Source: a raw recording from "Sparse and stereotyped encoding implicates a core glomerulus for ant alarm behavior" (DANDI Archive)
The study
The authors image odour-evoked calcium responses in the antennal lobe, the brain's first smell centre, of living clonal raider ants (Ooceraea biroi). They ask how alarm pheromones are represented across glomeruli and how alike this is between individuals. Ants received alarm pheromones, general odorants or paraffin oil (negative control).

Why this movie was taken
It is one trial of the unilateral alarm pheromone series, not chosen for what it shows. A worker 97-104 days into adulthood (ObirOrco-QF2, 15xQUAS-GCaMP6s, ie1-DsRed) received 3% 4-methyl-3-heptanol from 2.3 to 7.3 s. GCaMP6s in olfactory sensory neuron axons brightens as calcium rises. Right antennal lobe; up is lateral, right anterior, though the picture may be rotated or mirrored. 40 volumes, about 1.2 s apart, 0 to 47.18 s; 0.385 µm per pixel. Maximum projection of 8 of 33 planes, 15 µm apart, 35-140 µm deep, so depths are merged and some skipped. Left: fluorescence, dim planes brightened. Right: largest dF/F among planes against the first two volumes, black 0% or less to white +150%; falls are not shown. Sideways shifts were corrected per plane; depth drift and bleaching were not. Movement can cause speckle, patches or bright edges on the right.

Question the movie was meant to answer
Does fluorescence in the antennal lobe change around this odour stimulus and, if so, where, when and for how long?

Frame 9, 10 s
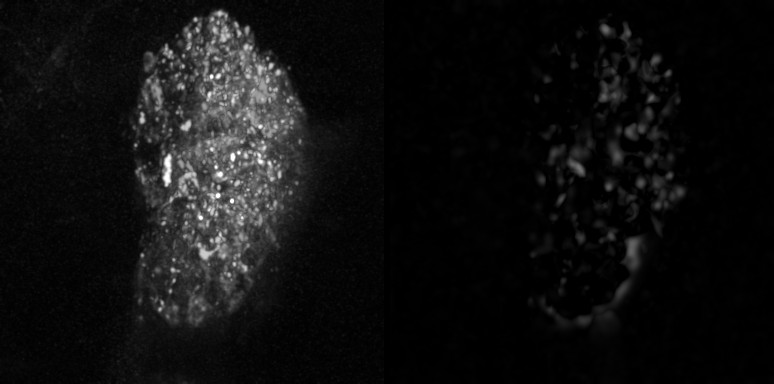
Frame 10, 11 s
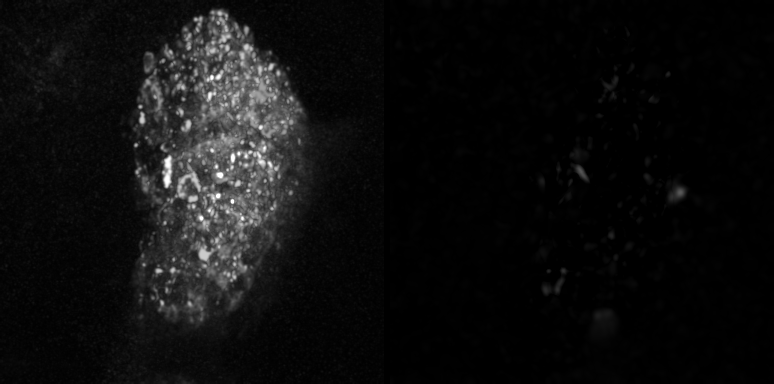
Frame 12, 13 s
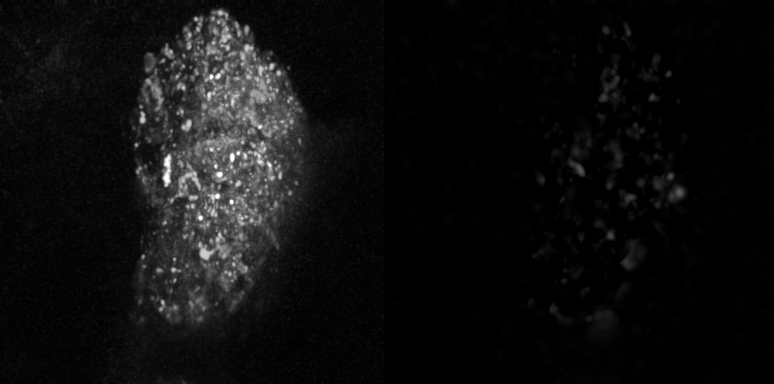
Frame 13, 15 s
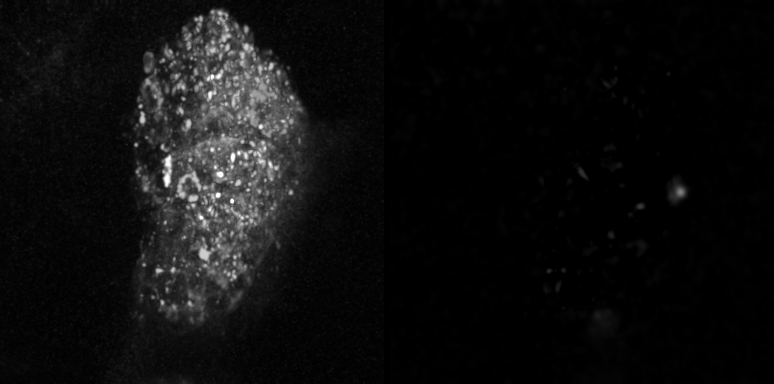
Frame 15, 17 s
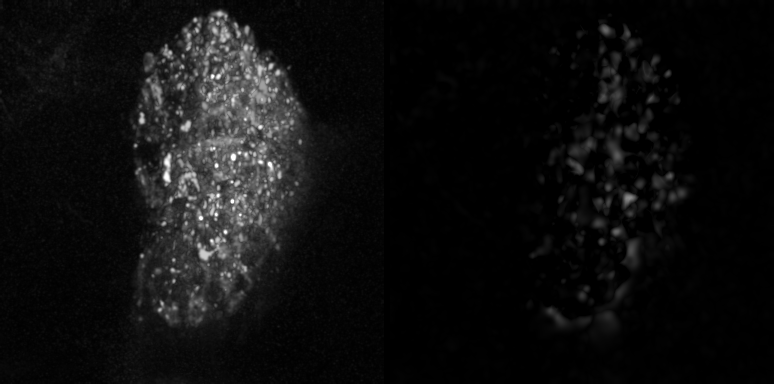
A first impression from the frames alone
Anterior edge endings keep brightening for about 16 s after valve closure and stay raised to the end. Seen: a compact spot, over a grain not visible in the first volumes, appears by 10 s, grows through the settled volumes at 11, 15 and 19 s, is brightest at 23-25 s and is still clear at 46-47 s. It repeatedly dims when the lobe moves and recovers on realignment. Known: GCaMP6s decay after brief activity takes seconds at most, so sensor kinetics alone should not give this course after a 5 s pulse. Inference: lingering odour, prolonged firing of one receptor type, or slow calcium clearance in these endings. Strongest rival: slow depth drift carries a bright grain into a sampled plane. The grain appeared before the clearest slow anatomical change at about 22-23 s, and the same site rose in a second recording from this ant, but drift could still shape the slow rise and plateau.

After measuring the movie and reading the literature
A slow, lasting smell signal at one spot
In one ant, a spot about two micrometres wide at the edge of the smell centre brightened several seconds after an alarm-scent valve opened and was still raised 40 seconds later, in both of two trials with that scent, though no scent-free control could be checked.

What is missing comes first. No paraffin-oil trial, raw planes, red reference signal or odour measurement at the antenna was available. Odour dependence and the cause of the long duration are therefore inferred.

What is seen: in 2 of 2 trials of 4-methyl-3-heptanol in one ant, the same spot, about 2 µm wide at the presumed anterior edge, brightens several seconds after the valve opens. In the main movie it rises between 7.3 and 9.7 s, roughly doubles by 15.7 s, peaks near 23-25 s and keeps about half its rise at the end. It is the largest local rise in the lobe in all three time windows. These are display values, not calibrated fluorescence.

Could movement or the projection have made it? The picture is a maximum over 8 of 33 planes, so a grain shifting in depth can seem to brighten, and brightness here does depend on how well the local picture matches the baseline. The lobe also moves from about 4.8 s, within the stimulus. Still, in 16 of 16 comparisons of frames with equal match, the later frame is clearly brighter, 19 neighbouring grains do not follow, and growth to 23 s remains after match is included in a fit. The repeat trial moved differently, yet the spot started at nearly the same time and was again first in rank early on. Not all of the repeat agrees: growth was shallower, matched comparisons gave 3 of 5, one other grain rose and decayed, and the spot ranked 22nd at the end.

With 6-methyl-5-hepten-2-one the site was flat, but the local picture there matches the main movie poorly (0.70-0.80), so I do not claim that the spot is selective. An air-flow response is not excluded.

The duration looks less remarkable than first proposed. Other glomeruli in 2 of 2 6-methyl-5-hepten-2-one movies start at 8.5-9.7 s, peak at 26.6 and 30.2 s and keep 75-83% of their rise. A later study by the same laboratory, PMC11265976, measures the peak in frames 9-14, about 10-16 s here, and sums through frame 40. Delayed arrival of odour and slow responses seem ordinary for this preparation. Lingering odour, continued firing and slow clearance stay unseparated; prolonged responses have been reported in fly receptor axons, fly receptor neurons and carpenter-ant projection neurons.

The source paper was not found and figures could not be viewed. What is left as new is small: the time course of one site in one ant. A photoionisation trace showing the odour gone by 12 s, with a paraffin control, would make it interesting.

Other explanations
1. Depth drift carries a constant bright grain into a sampled plane: about 12% as the whole cause; shaping of amplitude and slow rise is likely. For: brightness depends on local match, both repeats start from a similar plane, movement may be stimulus-locked, and two of three planes are missing from the projection. Against: 16 of 16 matched pairs, control grains, and the same site and onset with different movement. A match coefficient is not a depth measurement, so this is not closed. 
2. Air-flow, mechanical or movement-linked calcium response: about 10%. For: lobe moves from 4.8 s; no paraffin movie. Against: the 6-methyl-5-hepten-2-one trial is flat at the site (at most +24% within 10 px), but its plane matches poorly (0.70-0.80), so odour selectivity is not established. 
3. Spontaneous event in one axon: about 3%. Against: same latency twice. 
Within the preferred explanation, lingering odour (about 45%), prolonged firing (25%) and slow calcium or indicator clearance (30%) are guesses; nothing here separates them.

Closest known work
Nearest: PMC11265976 (opened in part): same species, indicator line, odour and laboratory; whole-glomerulus responses in a late window, and a slower decline for 3-hexanone in PG_b of old ants. What is left: the course of one small site at 3% 4-methyl-3-heptanol in one ant. 
PMC2841603 (opened in part): carpenter-ant projection neurons after 1 s odours; slow returns of several seconds, some prolonged tonic components. Differs: second-order neurons, Fura-2, shorter times. 
PMC5960692 (opened in part): fly receptor-neuron axons classed as on, off or prolonged after 10 s odours with a photoionisation-checked pulse; in most glomeruli, positive responses returned to baseline within 20 s. 
PMC4735300 (opened in part): some odours drive fly Or42b neurons for minutes after 0.5 s, by electrophysiology. 
PMC6581506 (not opened, abstract): fly receptor-neuron axon calcium is sustained on long timescales, unlike firing at the antenna. 
PMC13733831 (opened, abstract only): spontaneous calcium activity in developing ant sensory neurons; bears on rival 3.

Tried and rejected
Unique kinetics: rejected, as slower courses appear in 2 of 2 6-methyl-5-hepten-2-one movies. Selectivity for 4-methyl-3-heptanol: not kept, because the plane match in the one comparison movie is poor. Drift as the whole cause: disfavoured by matched pairs, neighbouring grains and the map of local maxima, not excluded. Same pixel in other ants: dark background, not counted as absence. Broad persistent patches in other right panels, where image match falls, were not counted as responses. The projection: a maximum over 8 of 33 planes, brightened for dim planes, can itself turn a depth shift into apparent brightening at a fixed place; it cannot easily explain the same site and latency twice.

